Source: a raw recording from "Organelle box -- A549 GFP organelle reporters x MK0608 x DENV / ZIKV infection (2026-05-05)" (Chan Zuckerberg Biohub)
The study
Live human lung adenocarcinoma cells (A549), each well carrying one GFP organelle marker and one mCherry virus reporter, are imaged with or without dengue or Zika virus, and with the antiviral MK-0608, an inhibitor of viral genome replication, or its solvent DMSO.

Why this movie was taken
It is one of 16 fields from well F3, uninfected cells with 30 µM MK-0608, a drug-only control for comparison with uninfected DMSO (F2) and Zika DMSO (F4) wells. Fields may overlap and are not independent replicates. Top left: GFP-TOMM20, mitochondrial outer membrane (maximum projection, perhaps not the full cell depth). Top right: label-free phase, one plane. Bottom left: mCherry pAL17, a Zika translocation sensor; from general knowledge, such sensors are anchored in the endoplasmic reticulum and enter the nucleus when cut by the viral protease. Bottom right: merge, GFP green, mCherry magenta. Four frames, at 0, 6, 12 and 18 h after the first; 0.353 µm per pixel. Spinning-disk confocal; fixed contrast, gamma 0.7, bright parts can saturate; no bleaching, drift or focus correction. Cells can move, divide or detach unseen between frames.

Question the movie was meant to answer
In uninfected cells given MK-0608, do the mitochondria, the sensor's distribution, or cell number and shape change over 18 h?

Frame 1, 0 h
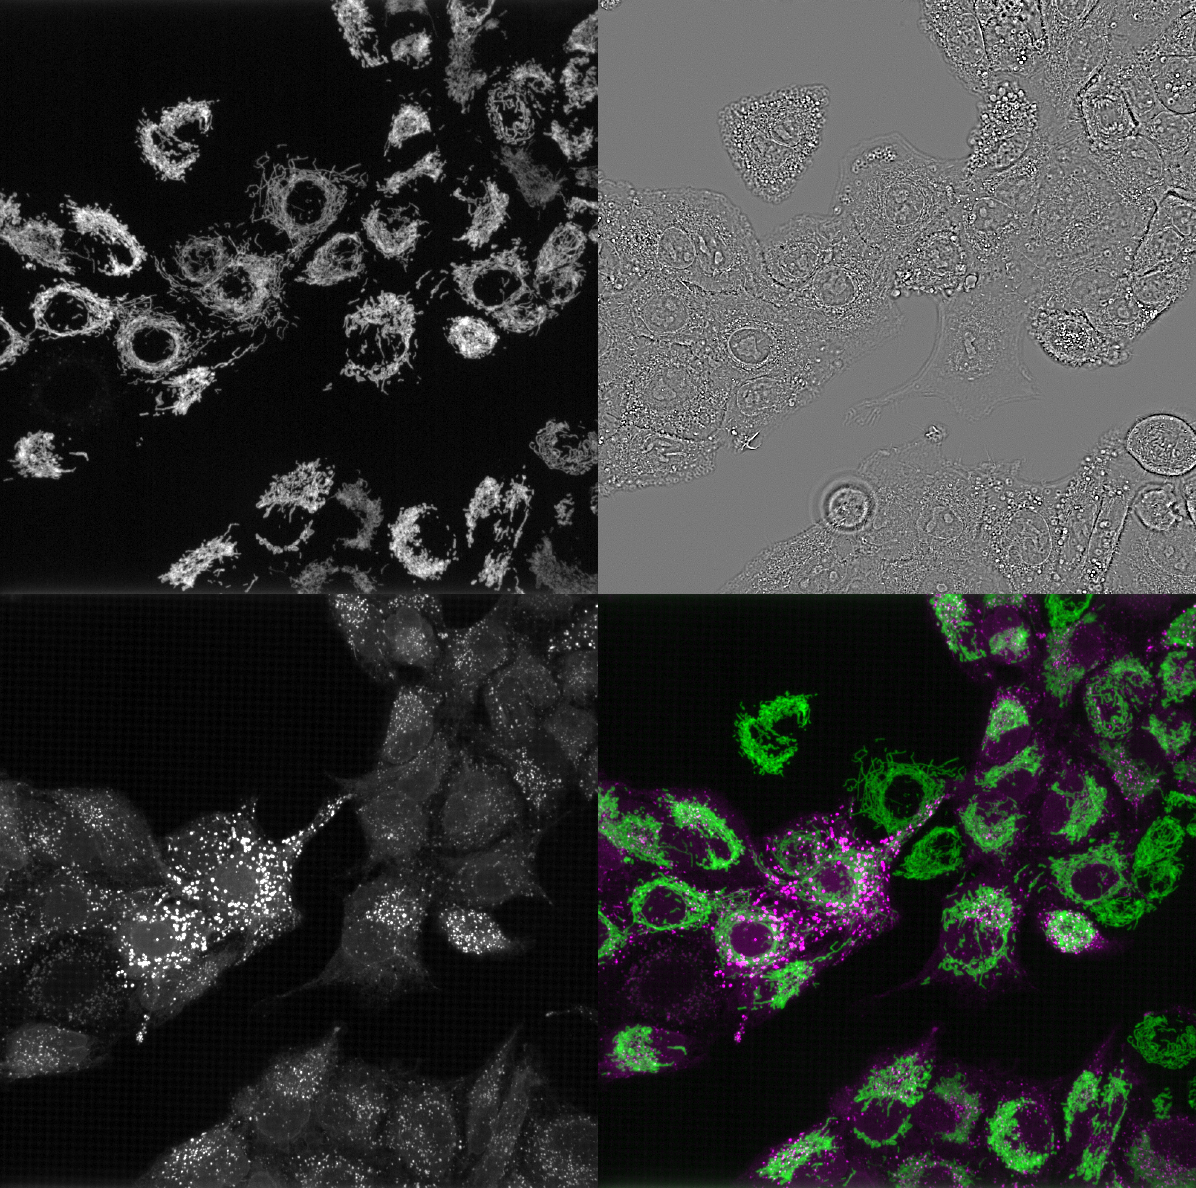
These A549 lung epithelial cells report on their own organelles and on a virus they have not met. GFP-TOMM20, part of the import receptor on the mitochondrial outer membrane, marks a network that normally fuses, divides and moves along microtubules. The sensor, presumably held on the endoplasmic reticulum, should release mCherry to the nucleus only when the Zika protease cuts it. MK-0608 is a nucleoside analogue that blocks the viral polymerase. With no virus here, any drug effect must come from the host. Mitochondria are a sensible place to look: the mitochondrial RNA polymerase can insert the related 2'-C-methyl-ATP, though poorly, and then stops elongating (PMC3499576).

The cells begin in flat, cohesive patches with open space between them. Most have a dense perinuclear mitochondrial network with thread-like branches, and a few have more compact masses; there is no widespread fragmentation. One cell on the left barely expresses TOMM20. Sensor expression varies too. The isolated granular body has almost none; it holds two nuclei, each with its own crescent of mitochondria, so it is probably a close pair of cells. Two or so neighbours elsewhere are packed with bright puncta, probably aggregated or lysosomal reporter. Diffuse mCherry already fills some nuclear outlines, which without virus cannot be viral cleavage.

The population is probably already cycling. In the upper right patch a rounded cell has two opposed dense bands about 8 µm apart inside a shell of mitochondria, as in anaphase, and a large rounded, sensor-poor cell beside the lower patch may also be mitotic. A refractile sphere there shows almost no TOMM20 or sensor in the imaged depth, so it is more likely detached or dead. Drug exposure before this frame is not stated, so this may not be an untreated baseline.

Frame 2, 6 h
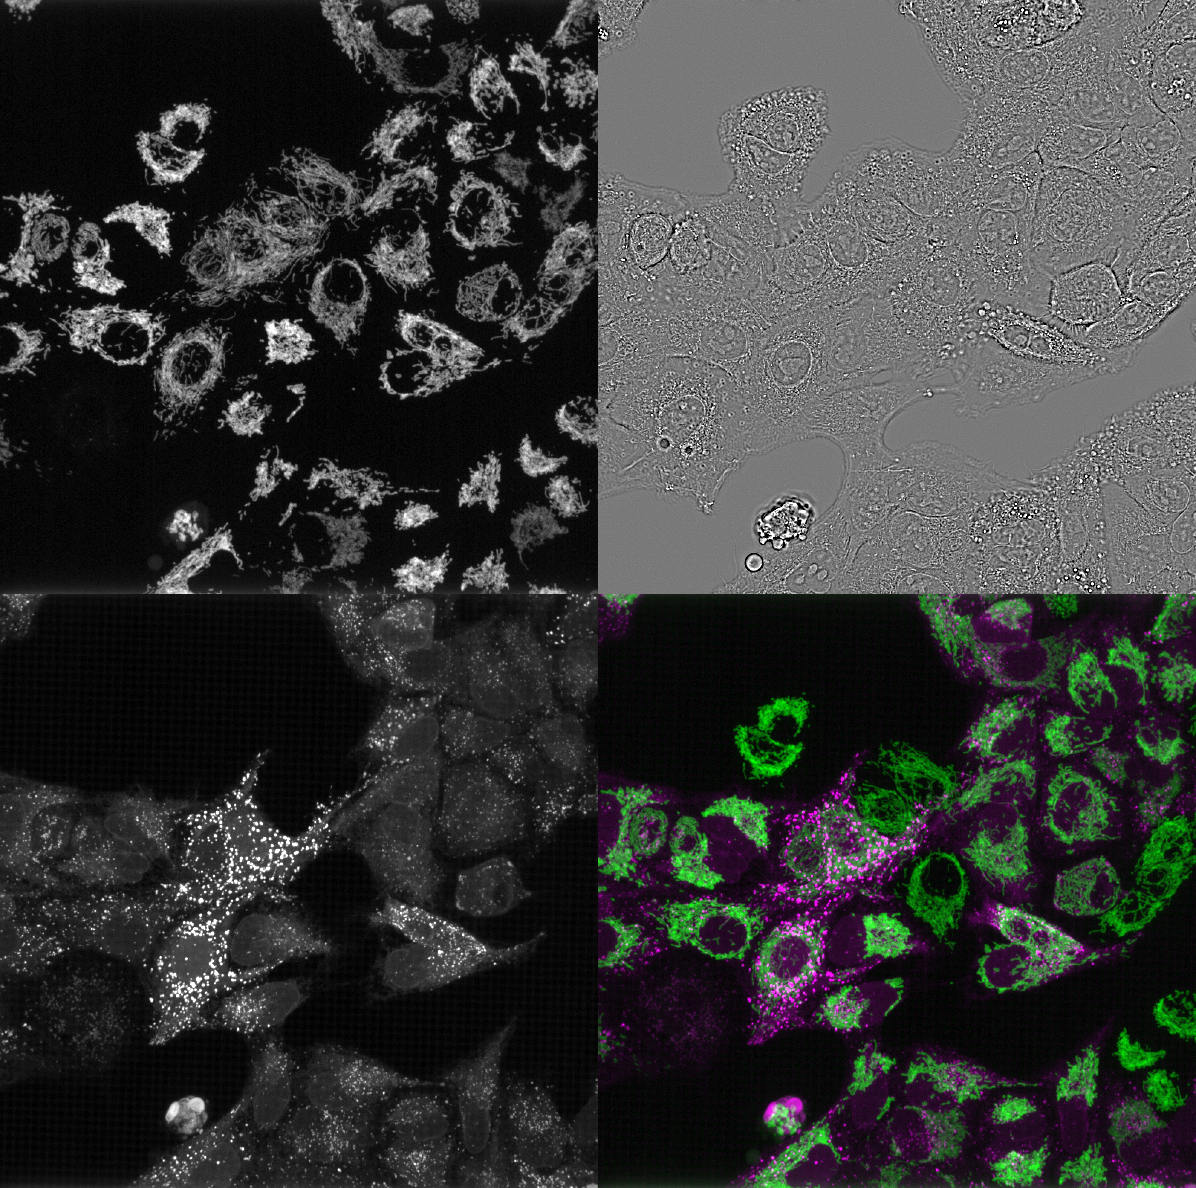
The A549 cells keep spreading and migrating with MK-0608 present; covered ground rises from roughly 75% to 81%. The central and lower patches now meet through a thin bridge of cytoplasm. The patch below has advanced to meet the isolated granular pair, whose mitochondria have barely moved and whose shared border is now visible. A compact, granular cell with bright sensor puncta at the patch edge has probably flattened into the spindle-shaped cell now there. The spindle holds two abutting nuclei, each ringed by mitochondria, so it looks binucleate or very recently divided; a flatter cell with weaker sensor lies against it. Two small, rounded neighbours in the left patch could be recent daughters, but no division was caught. Above the central patch, two sensor-poor nuclei lie where one was clear before, again consistent with division.

One cell in the lower gap has died or is dying: its surface is blebbed, its mitochondria are clumped and mCherry fills it, suggesting apoptosis. Whether it was the earlier refractile sphere is unclear, and one death does not implicate the drug.

Elsewhere mitochondria remain threaded around nuclei, with no general fragmentation. The sensor stays punctate in the same brightly expressing central cells, with similar diffuse nuclear background, as expected without viral protease.

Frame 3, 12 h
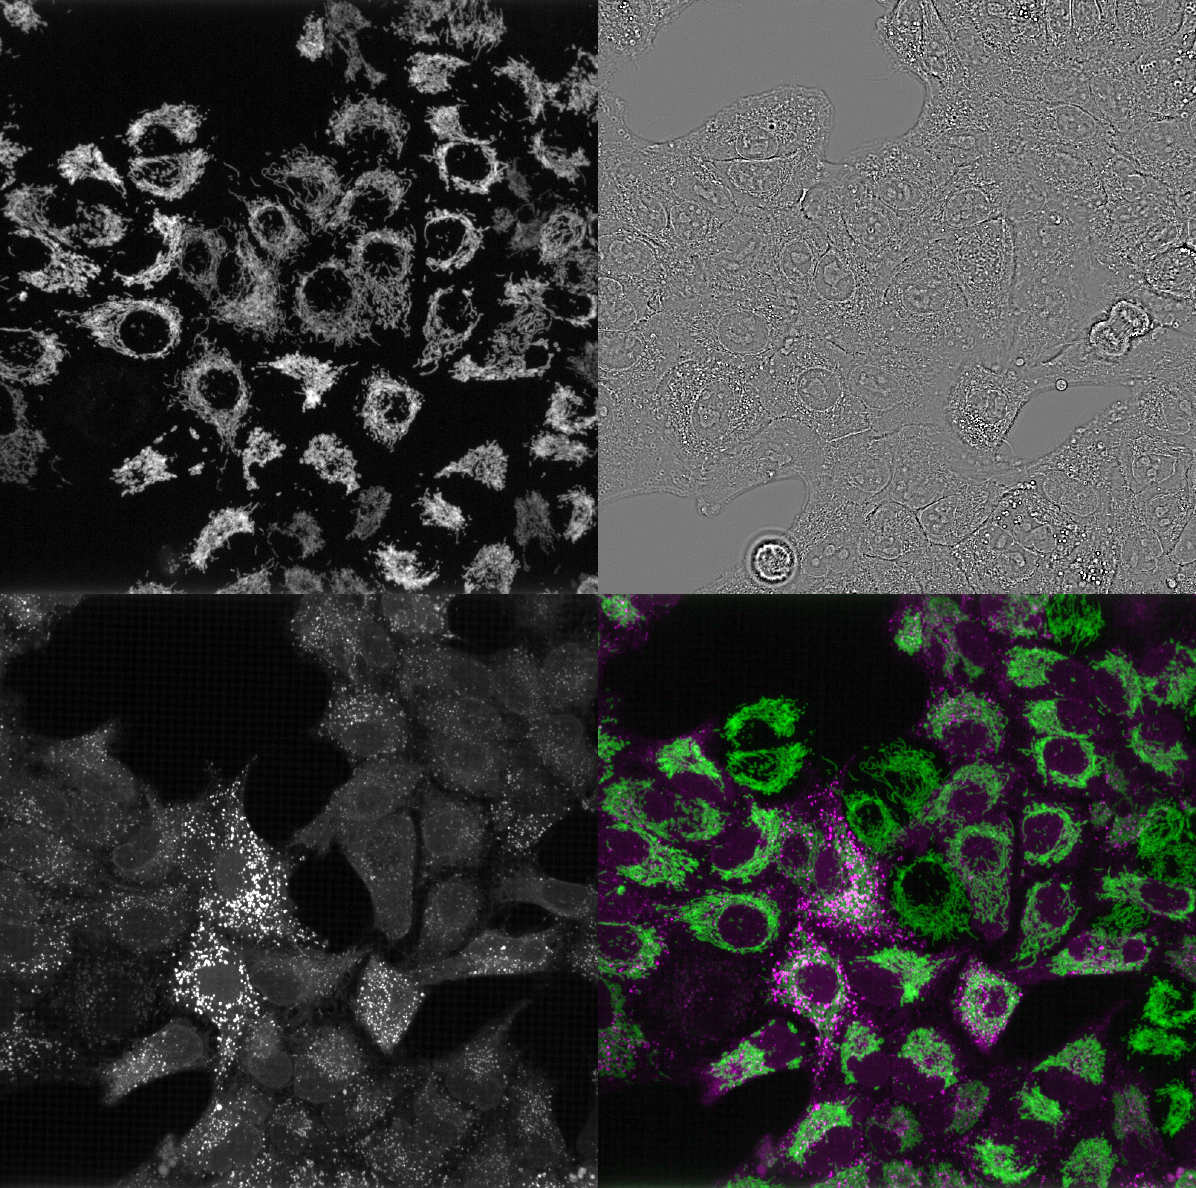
The A549 cells are closing ranks into a more continuous epithelial sheet, now covering close to nine-tenths of the ground. Migration and spreading have nearly filled the gap between the central and lower patches, and nuclei are more crowded, though division and arrivals from outside cannot be separated. The two sensor-poor granular cells, each with its own mitochondrial network and a sharp border between them, have flattened against the patch. The two-nucleus spindle cell has probably shortened and moved rather than split: a compact cell with the same dense sensor puncta still holds two abutting nuclear lobes, and its weaker-sensor neighbour is probably the elongated cell now beside it. A refractile, two-lobed, sensor-poor body next to them could be late cytokinesis or a detaching cell.

The corpse, if the same one, has lost nearly all TOMM20 and mCherry signal, consistent with late membrane rupture, though it may also have lifted out of focus.

Mitochondria remain mostly threaded. In the centre, the overlapping cells of the last frame have slid apart, so each nucleus shows its own ring or cap of mitochondria and the long filaments are easier to assign; this need not mean that the networks themselves were remodelled. Sensor remains in puncta without a clear nuclear shift, so nothing yet suggests a general drug effect.

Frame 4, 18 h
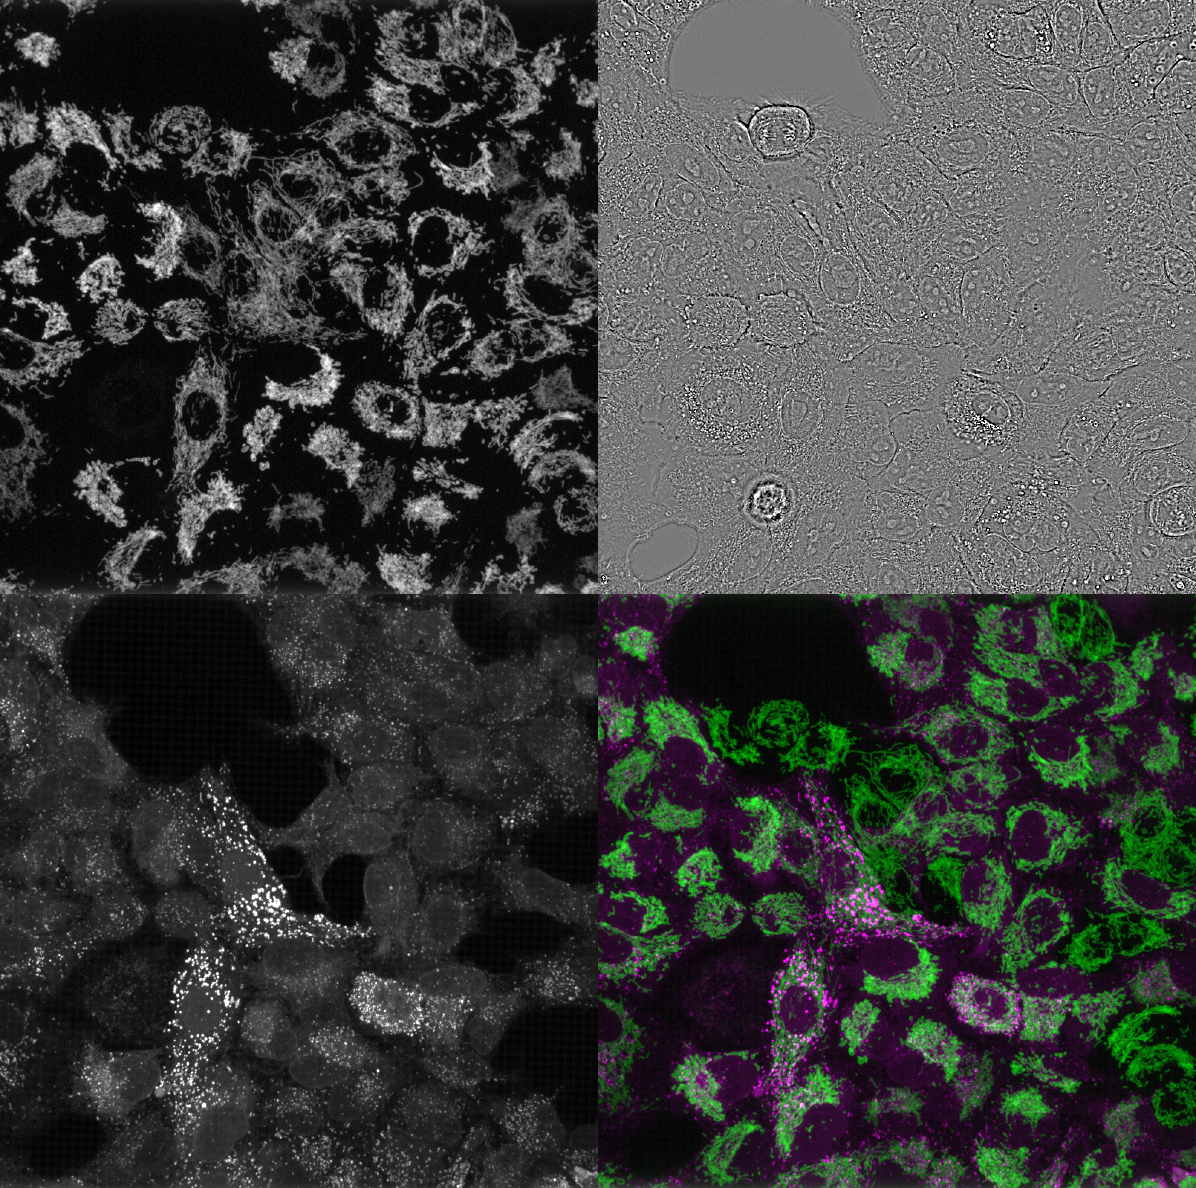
The A549 cells are still proliferating and closing the sheet under MK-0608. In the left patch, a large cell with a ring of mitochondria has been replaced by two smaller, mirror-image cells, their mitochondria radiating from a narrow junction between them, very probably daughters in late cytokinesis. At the upper gap, one sensor-poor cell has rounded up with fine retraction fibres. Two dense bands face each other about 8 to 9 µm apart inside it, with mitochondria around and between them, so it is probably in anaphase. Another rounded, sensor-poor cell at the right edge, with mitochondria around a clear centre, may also be mitotic. The two-lobed body at 12 h has given way to flat, sensor-poor cells with intact networks, favouring division over detachment. Migration and spreading have closed the central gap and nearly the lower one, leaving mainly the upper gap open; the signal-poor corpse probably now lies on the sheet.

The central sensor-rich cell is stretched, with long mitochondrial filaments along it, while sensor-poor neighbours overlap it again. Filament alignment therefore follows cell shape and crowding, with no sign of lasting damage. Sensor remains punctate, without a clear nuclear shift. No general toxicity is visible, but slowed growth needs the DMSO comparison, and TOMM20 shape does not measure respiration.

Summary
A549 epithelial cells migrate, divide and join into a sheet, while their mitochondria follow cell shape. GFP-TOMM20 reports outer-membrane shape, and the sensor should remain outside nuclei unless the Zika protease cuts it. At 0 h the cells formed separate patches with mostly perinuclear, thread-like mitochondrial networks, and one cell was probably in anaphase. By 6 h a bridge had joined two patches, and one blebbed cell with clumped mitochondria was probably apoptotic. By 12 h the sheet had nearly closed and a two-lobed body was probably dividing. By 18 h a probable pair of daughters lay in the left patch, and a sensor-poor cell had rounded, probably in anaphase. In hindsight, the rounded cell at the right edge at 0 h, with mitochondria throughout it, may also have been mitotic: two small sensor-poor cells lay nearby at 6 h. Sensor puncta persisted throughout, brightest in the same few central cells.

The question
Mostly answered for gross effects. Mitochondrial networks showed no general fragmentation, swelling or loss of TOMM20: the number of separate mitochondrial pieces per TOMM20 area was steady, as it broadly was in two uninfected DMSO fields, but rose by about half in a Zika DMSO field. TOMM20 brightness fell slightly, as with DMSO. The sensor stayed punctate with a variable diffuse nuclear background and no general nuclear shift; in the Zika field many nuclei filled with mCherry by 12 h, so the sensor can report cleavage. Covered ground rose from about 75% to 96% (two DMSO fields: 67 to 78% and 61 to 78%), and division-like cells appear at 0, 12 and 18 h, though migration also contributed. One probable death began by 6 h. Nothing here suggests strong toxicity from MK-0608. These few fields cannot exclude modestly slower growth, subtle changes or impaired respiration, nor show whether the drug acted before 0 h; independent wells, counted cells and a respiration assay are needed.

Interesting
Reporter expression is mosaic and persistent. One large left-patch cell stays TOMM20-dim and apparently undivided for 18 h, while sensor-poor cells occur in neighbouring groups that probably grow by division. This could reflect inherited transgene silencing or loss. The pattern is clear, the cause a guess; lineage tracking and transgene sequencing or RNA FISH would test it.

Diffuse mCherry fills some nuclear outlines without virus, modestly above the dim cytoplasm between puncta. Free mCherry, host cleavage or out-of-focus cytoplasm could explain it, limiting sensitivity to weak cleavage. I am fairly sure of the signal, less of its depth; confocal stacks, a cleavage-resistant sensor and immunoblotting would separate these.

One sensor-bright cell seems to keep two abutting nuclei from 6 to 18 h while changing from spindle to compact. It may be a stable binucleate cell from failed cytokinesis, or have one deeply cleft nucleus; a drug cause is not indicated, since a two-nucleus cell is also seen with DMSO. I am moderately confident; a DNA dye, a membrane marker and imaging every few minutes, with and without MK-0608, would test it.

